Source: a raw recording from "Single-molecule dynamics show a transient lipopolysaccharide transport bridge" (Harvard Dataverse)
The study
The authors label one subunit at a time (LptA, B, C, D or E) of the machine that carries LPS from the inner to the outer membrane of bacteria (inferred to be live Escherichia coli). They film single molecules by TIRF microscopy, with fast recordings for tracking and slower ones for spot lifetimes, in untreated and perturbed cells.

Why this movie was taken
It is one of many lifetime recordings, made to collect how long single spots last. Grey is fluorescently labelled LptC, the inner-membrane-anchored subunit (tag and dye unknown). Cells are untreated, no stimulus is recorded, and cell outlines are not shown. TIRF lights only the side of each cell next to the coverslip. 150 frames, 0.50 s apart, 0 to 74.8 s, the start of a 200 s recording. The view is a spot-rich 30.7 µm square, 0.080 µm per pixel after 2x enlargement, lightly smoothed, background-subtracted, with fixed contrast and no bleach or drift correction. Spots can also vanish by bleaching, blinking or leaving the lit zone; some may be dye stuck to the glass. Brightness and spot counts cannot be compared between movies.

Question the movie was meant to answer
How long do individual LptC spots remain visible in untreated cells, and do they move or stay in place?

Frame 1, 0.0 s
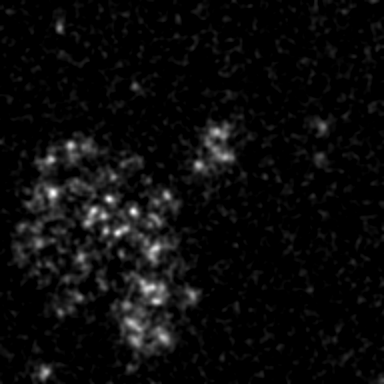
LptC sits in the inner membrane of these bacteria, held by a single transmembrane helix with its folded domain in the periplasm. From other work, the ATP-driven transporter LptB2FG lifts LPS out of the inner membrane and passes it to LptC. LptA then links LptC to LptD/LptE in the outer membrane, forming a bridge along which new LPS is pushed to the cell surface. LptC that is not in a bridge should diffuse in the fluid inner membrane, whereas LptC in a bridge should be almost immobile, because outer-membrane proteins barely move. How long a spot persists in place therefore bears on how stable a bridge is, although bleaching also sets an upper limit on what can be seen.

At the start, LptC is spread over a patch more than 10 µm across, far larger than one E. coli, so this is probably a cluster of adjoining cells, with a smaller group a few micrometres wide beside it. Within the patch, LptC forms separate compact spots, some touching, over a dimmer mottled signal. The compact spots could be slow or tethered molecules, and the dim signal moving, out-of-focus or crowded ones. The few isolated spots may be dye on the glass. One frame cannot show motion or lifetime.

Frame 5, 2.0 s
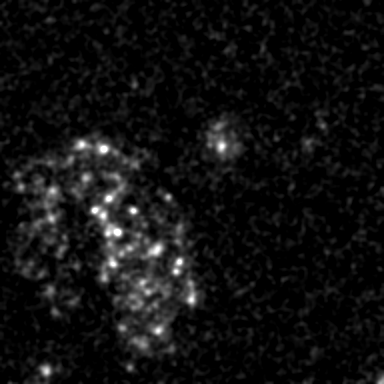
LptC is behaving as at least two populations: some molecules hold position while much of the rest rearranges between frames. Near the middle of the large patch, at least three compact LptC spots stay within roughly 0.1 µm for the full 2 s, with dimmer neighbours also recurring in place. A freely diffusing single-helix membrane protein would typically move several tenths of a micrometre in one 0.5 s interval, so these molecules are probably tethered, as expected if they are in bridges to the outer membrane. Dye stuck to the glass beneath the cells could look the same.

Around them, the mottled LptC signal and many spots along the patch edge change pattern every frame, as does the smaller group, which fits unbridged LptC diffusing in the inner membrane. A bright spot in the lower patch holds from 0.5 to 1.0 s and is lost by 2.0 s, through release, bleaching or blinking. For the stationary spots, 2 s is only a minimum lifetime.

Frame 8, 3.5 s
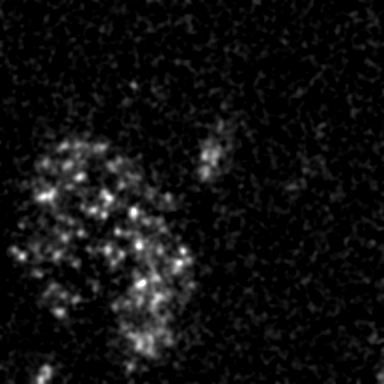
The tethered LptC population persists through this interval, so the minimum lifetime rises to about 3.5 s. Near the middle of the large patch, the three stationary LptC spots stay within about 0.1–0.2 µm. One keeps most of its brightness, while the other two dim without stepping away, possibly because the dye blinks or one of several overlapping dyes bleaches. A faint spot outside the patch also holds its place, arguing against stage drift. Because stuck dye can persist too, immobility alone does not prove a bridge.

Elsewhere LptC rearranges, and a bright cluster in the right-central patch is replaced by 3.5 s by a spot roughly 1 µm away, through movement or a different molecule.

In the smaller group, the LptC signal shifts by over 1 µm and turns from rounded to elongated, yet it stays inside one outline, about 5 by 2.5 µm, of a few rods packed side by side. The cells are staying put, so this is probably a handful of LptC molecules diffusing along and around them, in and out of the lit face, or blinking.

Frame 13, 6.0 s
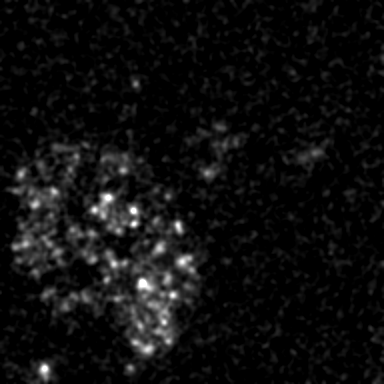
The tethered LptC population outlasts the rest, and its minimum lifetime rises to about 6 s. The three stationary LptC spots near the middle of the patch stay within roughly 0.1–0.2 µm; the two that had dimmed are bright again by 5.5 s, so that dimming was reversible and not a permanent loss. A fourth spot, lower in the patch, also holds from 3.5 to 6.0 s while its brightness fluctuates. This suits LptC held in bridges, though stuck dye is still possible.

Other LptC stays only briefly: a bright spot at the lower end of the patch appears by 4.0 s, holds through 5.5 s and has largely faded by 6.0 s. These may be short-lived bridges, or dyes that bleach or blink. The mottled LptC keeps rearranging.

The smaller group loses about half of its signal from 4.5 s, as a faint streak about 2 µm long, the length of one rod, lights up several micrometres away. The small group's outline does not shift. With so few labelled molecules per cell, LptC diffusing out of the lit face, or a few dyes going dark, is probably enough to make whole cells seem to fade, so such fading is poor evidence of bridge loss.

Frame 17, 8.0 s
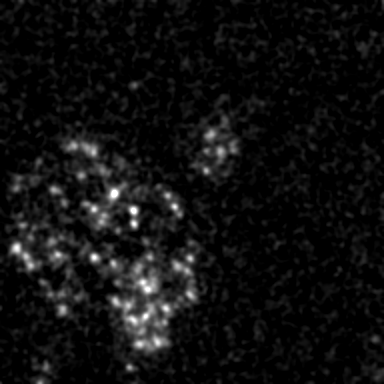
Two classes of LptC still coexist, and the longest-held molecules now have a minimum lifetime of about 8 s. Near the middle of the patch, the three stationary spots remain within roughly 0.1–0.2 µm. Two are a bright pair about 1 µm apart, while the third flares at 6.5 s, then dims in place. The fourth, lower spot also recurs, though from 7.5 s a neighbour about 0.7 µm away makes its identity less certain. Steady position with fluctuating brightness suits tethered LptC with a flickering dye, or stuck dye.

A bright LptC spot beside this trio fades by 7.0 s, and another appears about 0.7 µm away at 8.0 s. The gap means movement cannot be told from replacement. A spot outside the patch lasts through 7.5 s, then is largely lost within one interval, as bleaching or blinking could produce.

The smaller group is bright again at 8.0 s inside the same outline, so its earlier fading was reversible. That fits a small pool of LptC moving in and out of the lit face, or dyes switching back on, in cells that stay still. The faint elongated rod goes dark again.

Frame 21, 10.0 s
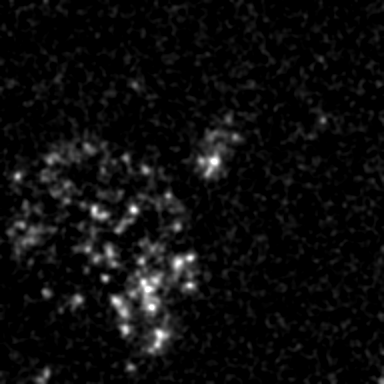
Neighbouring LptC molecules now show different fates, which points to events at single molecules rather than the whole cell lifting. In the bright pair near the middle, one stays bright and fixed within about 0.1–0.2 µm, so its minimum lifetime is now about 10 s. Its partner dims sharply by 8.5 s and is barely detectable by 9.5 s. Release from a bridge, bleaching or blinking could each do this. At 10.0 s a streak about 1.5 µm long runs obliquely from the surviving spot, perhaps LptC diffusing during the exposure or overlapping molecules. The third spot fades around 9.0–9.5 s and returns in place, again suggesting a flickering dye.

The fourth spot and its neighbour keep their 0.7 µm spacing, apart from brief smearing at 9.0 s, so they are probably two tethered emitters. By contrast, the bright LptC seen at 8.0 s beside the trio is gone by 9.0 s, a short stay.

In the smaller group, LptC concentrates along a narrow strip, then brightens at one end from 9.5 s. Its cells keep their outline, so this is probably LptC moving or pausing within them, and only spots that hold still there can be timed.

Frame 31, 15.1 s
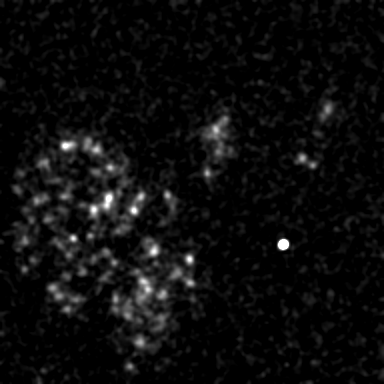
Tethered LptC persists while new molecules arrive and hold beside it, so the stationary population is turning over. The survivor of the former bright pair stays within roughly 0.1–0.2 µm, raising its minimum lifetime to about 15 s. A spot about 3 µm from it recurs in place, and the fourth spot also lasts, flaring around 12.6–13.6 s.

A spot appears about 0.9 µm from the survivor by 10.5 s and is gone by 12.6 s. It lies about 0.9 µm from where the lost partner sat, so it is not that dye blinking in place; it is another molecule, or the partner after moving.

Nearby, LptC appears by 11.0 s and stays fixed to 15.1 s, dimming briefly: perhaps a new bridge, or a dye switching back on. Another spot, in the upper patch, is bright only from 11.0 to 12.6 s. A steady spot on bare glass, away from any cell, goes dark at 15.1 s, showing that dye behaviour alone can end a 15 s stay.

The smaller group fades and recovers, and faint rods light up beyond it, probably as few LptC molecules enter and leave the lit face. The saturated disc at 15.1 s is far too bright for one LptC and is probably debris or a detector hit.

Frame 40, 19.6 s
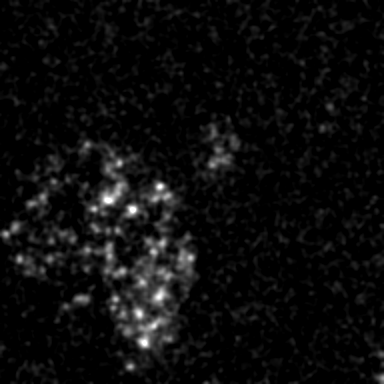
The most stable LptC molecules outlast this interval too, so their minimum lifetime rises to about 19.6 s if each position is still held by the same molecule. Near the middle of the patch, two spots about 3 µm apart stay within roughly 0.1 µm throughout. One stays bright and the other is dimmer. Such tight confinement suits bridged LptC, but an isolated spot just beyond the lower end is equally fixed and could be stuck dye.

The bright signal between them stretches and shifts by up to about 0.4 µm, notably at 17.1 s, so it is probably two or more overlapping LptC molecules, unsafe to count as one lifetime. A spot about 3 µm away keeps its place through 16.6 s, then drops to a faint remnant by 17.1 s. That abrupt loss suggests bleaching, blinking or release.

Elsewhere the mottled LptC keeps rearranging. The outlying rods fade and the patch's far flank thins by 19.6 s without any change in their outlines, probably as mobile LptC leaves the lit face or dyes go dark. The saturated disc lasted a single frame, making a detector hit likelier than debris.

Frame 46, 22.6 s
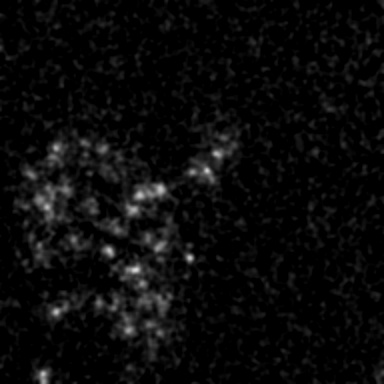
Several LptC molecules that had held since the first frame are lost within about 1 s of each other, while others stay. The dimmer mid-patch spot is gone after 20.6 s and a spot near the flank after 21.6 s. The brighter mid-patch spot keeps its place within about 0.1 µm to 22.6 s, but falls to roughly 60% of its brightness in one step at 22.1 s, as if one of two overlapping dyes went out. A spot beyond the lower end, apparently off the cells, also goes dark at 20.6 s, so bleaching or blinking can end a 20 s stay without any bridge.

By 22.6 s the patch's mottled signal has dropped by more than a third. The remaining spots stay sharp, and the smaller group and a fixed flank spot largely keep their brightness, so neither a focus shift nor mass bridge breakage fits well. Many mobile LptC may have left the lit face together; the cause is unclear.

LptC still starts short stays. One spot lights up by 20.1 s at the site vacated at 17.1 s, holds through 22.1 s, then drops to a remnant: a blinking dye, or a second molecule at one site. The flank spot sits on a rod's outline, so it may be tethered LptC as easily as stuck dye.

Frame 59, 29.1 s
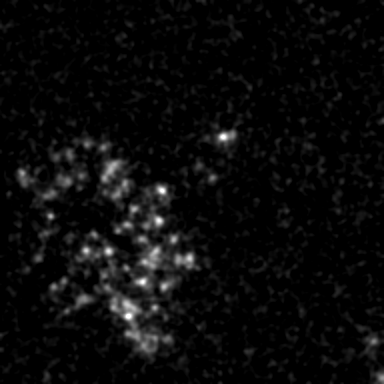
LptC regains sharp spots across the patch by 23.6 s, so the dimming at 22.6 s was reversible and was not mass bridge loss. Through it, tethered LptC persisted. The mid-patch spot keeps its place within about 0.2 µm from 22.6 to 29.1 s, at its reduced brightness and missing for at most a frame. That position has therefore been occupied for about 29 s, by one molecule or by successive ones. Another about 2.7 µm away, near the edge, and a third lower down recur in place while flickering.

Other LptC stays briefly: a bright pair about 1.6 µm apart at 23.6 s is largely lost by 24.6 s. A different spot vanishes by 26.1 s and returns in place at 29.1 s, through blinking or a new arrival.

The fixed flank spot also holds, flaring at 27.1–28.1 s, as tethered LptC or stuck dye would. In the smaller group, LptC fades, then concentrates at the far end, within an outline that does not move; a few molecules gathering by chance on one part of the lit face would look like this.

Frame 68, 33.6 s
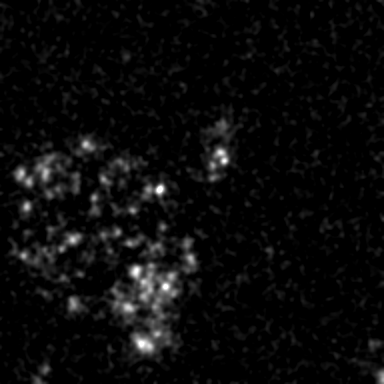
The longest-followed mid-patch LptC is being lost while other tethered LptC holds nearby. The position occupied since the first frame fades from 31.6 s and is then seen only intermittently, after about 31 s in view. By contrast, a spot at the patch's upper flank, nearest the smaller group, stays within about 0.15 µm from 29.1 to 33.6 s, dimming around 32.1–33.1 s and recovering, as bridged LptC with a flickering dye or stuck dye would do.

Along the flank below it, a fixed pair about 0.8 µm apart persists through 31.1 s. The inner spot is lost by 32.1 s while the outer recurs to 33.6 s, so that loss looks molecular. A second pair about 1 µm apart shines at 30.1–30.6 s and is lost by 32.1 s. In mid-patch, LptC appears by 30.6 s, holds to 32.1 s, then fades. A streak nearly 2 µm long beside it at 31.1 s may be diffusing LptC blurred by the exposure.

The patch's interior rods darken at 31.1–32.1 s and refill by 33.6 s, and the smaller group's signal lengthens toward the patch. The rods themselves keep their places, so mobile LptC redistributing or dyes switching is the likelier cause.

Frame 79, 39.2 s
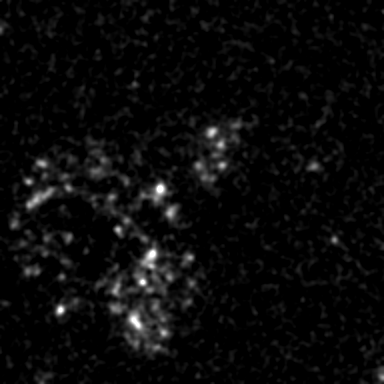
Tethered LptC continues to outlast its neighbours as the surrounding mottled signal changes. The upper-flank molecule nearest the smaller group stays within roughly 0.15 µm and is bright at 39.2 s, so its minimum lifetime is about 10 s counting from 29.1 s. The outer member of the former flank pair has now occupied its place since about 4 s, some 35 s. Deeper in the patch, another LptC spot flickers within about 0.2 µm from 34.6 s. Two spots at the lower end flare at 37.1 s and then remain, dimmer, so a large drop in brightness need not mean release. A spot on bare glass returns at 34.2 s, within about 0.1 µm of where it vanished 19 s before, so long dark spells followed by recurrence need no LptC at all.

By contrast, an LptC spot in the patch's interior appears by 37.1 s, peaks at 38.2 s and is gone by 39.2 s, through release, bleaching or blinking; the same site was lit at about 15–22 s. At the lower outer flank, a spot creeps about 0.6 µm along its rod from 37.1 to 38.7 s and then stops. The rod does not move, and this is too slow for free diffusion, so it may be a hindered LptC complex becoming held, or different molecules in turn.

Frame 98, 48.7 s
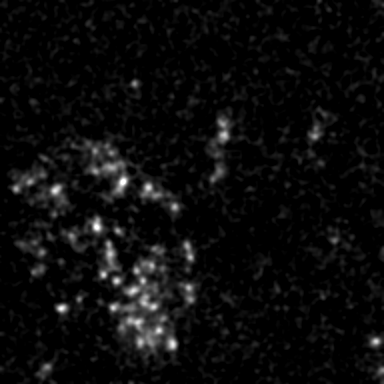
Tethered LptC outlasts much of its surroundings, and one long-lived molecule is probably lost. The upper-flank molecule nearest the smaller group stays within about 0.1 µm through 46.2 s, raising its minimum lifetime to about 17 s counting from 29.1 s, and is gone by 46.7 s. A neighbour about 1 µm away remains bright to 48.7 s, so release, bleaching or blinking explains the loss better than the cell lifting.

Deeper in the patch, a dimmer spot recurs within roughly 0.3 µm throughout. The lower outer-flank spot, which had been creeping along its rod, now flickers within about 0.2 µm, so whatever was moving is held. Another interior LptC spot flares at 45.7 s and is lost by 47.2 s.

Well outside the patch, an isolated spot that came on abruptly at about 39 s holds throughout, as dye newly stuck to glass could do, so a late arrival that stays put need not be a new bridge. In the smaller group, LptC signal narrows into a chain about 5 µm long within the unchanged outline, probably because only molecules in one line of rods are lit.

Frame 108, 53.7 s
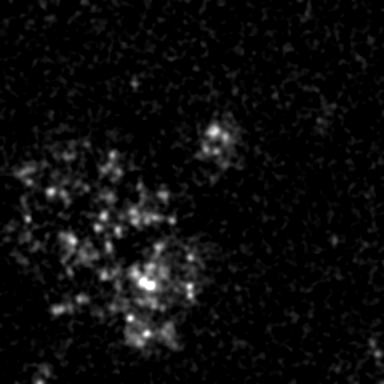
LptC keeps showing both persistent and brief stays, and flicker makes single lifetimes easy to underestimate. On the patch's inner edge below the smaller group, a spot recurs within about 0.2 µm from 48.7 to 53.7 s, as tethered LptC or stuck dye would. In the patch, another is dim at 48.7 s, bright at 49.7–50.2 s, dim, bright again at 52.2 s, then dim in place. Blinking, or other molecules passing through, fits better than repeated bridge breakage.

Closer to the smaller group, a bright spot appears by 50.2 s and stays fixed through 52.7 s, leaving at most a faint remnant at 53.7 s. Its neighbour, about 1.1 µm away, vanishes at 52.2 s and returns by 52.7 s. Two bright spots about 0.6 µm apart stand out in the lower patch by 53.2 s. One of them is at a position lit in nearly every frame since the start, so only its neighbour is new.

The smaller group's LptC turns from a chain into a rounded cluster at its far end by 53.7 s, while the patch's dark interior refills. The cells have not moved, so these are probably shifts in where a few mobile LptC sit, or which dyes are on.

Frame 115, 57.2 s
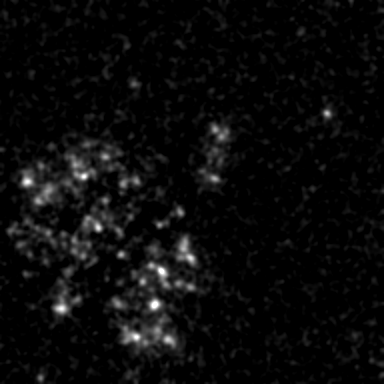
LptC again divides into short stays and persistent positions. The bright lower-patch pair holds still through 54.2 s, then dims by 54.7 s. The newer member falls to about a third, while the other drops by roughly 40% but stays detectable at the place it has held since the start. This is a short stay beside a lasting one, with a flickering or overlapping dye, rather than two bridges lost together.

Tethered LptC, or stuck dye, outlasts it. On the flank facing the smaller group, one spot stays within about 0.1–0.2 µm through 57.2 s, at a place occupied since about 4 s. Another spot along that flank holds from 53.7 to 56.2 s and is lost by 56.7 s while its neighbour remains. In the lower patch, a spot recurs in place from 54.7 s, nearly fading at 56.2 s before brightening, so again dimness need not mean release. On bare glass, the spot that came on at about 39 s goes out abruptly by 54.8 s: a stay of about 16 s with no cell involved.

The smaller group's LptC spreads from a rounded cluster into a thin, faint strand by 56.7 s, then brightens at both ends, within cells that stay in place. A bright spot far beyond it at 57.2 s is too recent to interpret.

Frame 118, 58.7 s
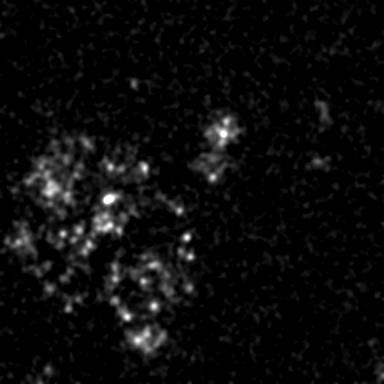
Tethered LptC keeps its footing while other molecules turn over around it. Two spots on the flank facing the smaller group, about 4 µm apart, stay within roughly 0.1 µm through 58.7 s, the lower one at a place occupied since about 4 s; another in the lower patch stays within about 0.15 µm despite dimming at 58.2 s. Bridged LptC would do this. So would stuck dye, as a fixed spot well outside the patch reminds us.

A bright interior LptC spot about 2.7 µm from the lower-patch spot stays just as still through 58.2 s, then drops out by 58.7 s, through release, bleaching or blinking. Near the lower end, another appears by 58.2 s and holds. In mid-patch, a dim recurring spot flares abruptly into an elongated bright one at 58.7 s, probably overlapping emitters, so it is unsafe as one lifetime.

The far spot holds place to 58.2 s, then gives way to a faint streak about 2 µm long, roughly the length of one rod. LptC let go and diffusing along its cell would look like this, as would other molecules showing once that spot went dark. The smaller group's signal fills into two lobes without any shift of its cells.

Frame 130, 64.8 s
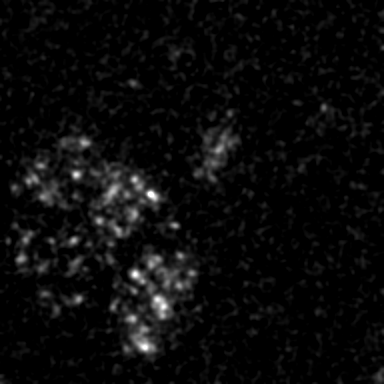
Tethered LptC turns over: older molecules disappear from the flank facing the smaller group while new ones settle nearby. The lower flank spot is last seen at 59.3 s, after about 55 s at one place, and the other bright flank spot of 58.7 s is lost by 60.7 s, through release, bleaching or blinking. On the upper part of that flank, LptC appears by 59.7 s and a second spot, about 1.8 µm away, by 61.7 s. Both stay within roughly 0.1 µm to 64.8 s, for minimum lifetimes of about 5 and 3 s. New bridges would look like this, as would dyes switching back on. A mid-patch spot also holds from 60.7 to 64.8 s, finally dimming, at the site lit at about 15–22 and 38 s.

In the lower patch, two positions recur within about 0.2 µm through 63.8 s, but one nearly vanishes at 60.7 and 62.8 s, so its continuity is uncertain.

Brief stays continue: the elongated mid-patch flare is gone by 59.7 s, as is the recent arrival near the lower end.

The smaller group's signal fragments, then refills as one dim body inside the same outline, probably as its few LptC molecules move or blink. The fixed spot outside the patch argues against stage drift.

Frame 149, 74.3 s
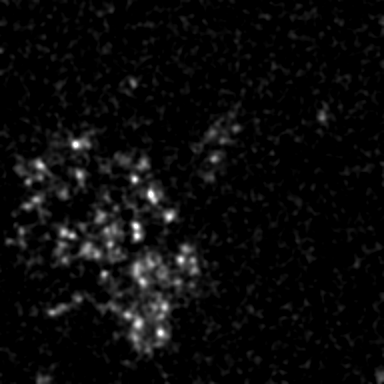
The tethered LptC molecules that settled on the upper flank before 64.8 s are still in place, so the two arrivals about 1.8 µm apart are a lasting pair. One stays bright within about 0.1–0.2 µm to 74.3 s. The other flickers but recurs in place, giving each a minimum lifetime of roughly 12–14 s if it is the same molecule throughout. Bridged LptC would do this, though stuck dye is not excluded; the isolated spot outside the patch is equally steady, so the stage has not drifted.

An older stay ends: a mid-patch spot lit since the first frame, long dim and steady, is last seen at 67.3 s. Inward of the bright spot, another LptC holds from 67.8 to about 73 s, within roughly 0.15 µm of the site vacated at about 31–35 s, and is gone by 74.3 s, when a pair about 0.8 µm apart stands roughly 1.2 µm away. Release and rebinding, or bleaching and unrelated arrivals, would look alike. A bright spot on the lower flank at 66.3 s has faded by 67.8 s, a brief stay.

The patch's dark lower interior fills by 72.8 s and partly empties again as the smaller group thins, with all the rods in place, so mobile LptC probably comes and goes from the lit face.

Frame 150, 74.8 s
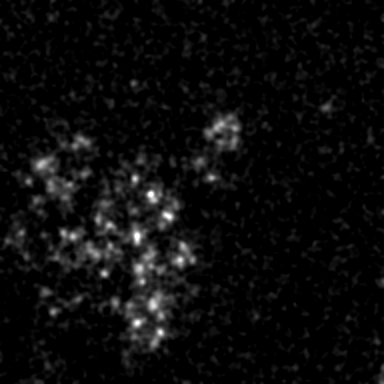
LptC again splits, within a single 0.5 s step, into molecules that hold their footing and molecules that do not. The lasting pair on the upper flank stays within about 0.1 µm, extending the minimum lifetimes to roughly 13–15 s if the molecules are unchanged. Several mid- and lower-patch LptC spots are equally still, as bridges or stuck dye would be. In the recent 0.8 µm pair, one member persists, slightly elongated, while the other disappears through bleaching, blinking, release or a move toward its partner. A bright spot at the patch's far upper edge is also lost, and the mottled signal rearranges.

The smaller group's signal turns from a thin strip into a rounded cluster at its far end in one step, inside an unchanged outline, so LptC molecules, not cells, have moved or switched on there.

Over 75 s, many LptC spots last about 1–5 s, some positions persist for 10–30 s, and a few are occupied for 55 s or more, one of them from first frame to last. These are visible times, not bridge lifetimes, until bleaching, blinking and replacement at one site are corrected for.

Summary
LptC is anchored in the inner membrane by one helix. From other work, it receives LPS from LptB2FG and, through LptA, can join a bridge to LptD/LptE in the outer membrane. Bridged LptC should barely move, while free LptC should diffuse.

In a colony of tightly packed rods that stay in place for all 75 s, LptC showed both behaviours throughout. Compact spots held within about 0.1–0.2 µm while dimmer mottled signal rearranged every 0.5 s. One lower-patch position was lit in nearly every frame, one mid-patch position from 0 to 67 s, a flank one from about 4 to 59 s, another mid-patch one from 0 to about 31 s and an upper-flank one from 29 to 46 s. Many others lasted only 1–5 s, with new arrivals nearby. Isolated losses beside surviving neighbours, as at 8.5 and 46.7 s, point to single-molecule events. The patch dimmed at 22.6 s and recovered within about 1–2 s without blurring, for an unclear reason. The smaller group's changing shape is LptC moving or blinking inside still cells.

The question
The movie answers partly. Many LptC spots stay visible for about 1–5 s, roughly 30 positions in the patch for more than 10 s, and about 10 for more than 30 s. The long values assume the same molecule throughout; brightness steps suggest that some positions held more than one dye.

Distinct spots mostly stay in place. The mottled signal probably includes mobile LptC, but 0.5 s sampling is too slow to follow it. Streaks at 10.0 and 31.1 s may be motion blur.

Visible time is not bridge lifetime. Spots that appear to lie on bare glass lasted about 2, 16 and 20 s, and one went dark for 19 s before returning in place, so dye behaviour alone spans much of this range. Stuck dye can mimic tethering, although long-lived spots are far denser under the cells than on the glass. Bleaching controls and lifetimes pooled across movies are needed.

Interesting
First, LptC signal returns to the same places. One mid-patch site is lit at about 15–22, 38, 53 and 56–67 s, and another, held to about 31 s, is lit again at 68–73 s. Such returns are somewhat commoner than chance placement predicts. Long-lived LptD/LptE sites might be revisited by successive LptC molecules, but the glass spot shows that blinking can do the same. Confidence is low. Two-colour imaging of LptC with LptD would test it.

Second, the patch's signal falls by about 30% over the first 20 s and then levels off, with bright spots still plentiful at 74.8 s. Molecules may be replenished from membrane outside the lit zone, or dyes may recover from dark states. I am fairly sure of the observation, not its cause. Counting spots over all 200 s in live and fixed cells, at different laser powers, would separate these.

Third, whole rods brighten and fade within a second or so while their outlines stay fixed, most clearly in the smaller group. A handful of LptC molecules diffusing around each cell, in and out of the lit face, would do this, as would blinking. Confidence is moderate. Comparing the flicker with that in fixed cells, or filming faster, would test it.

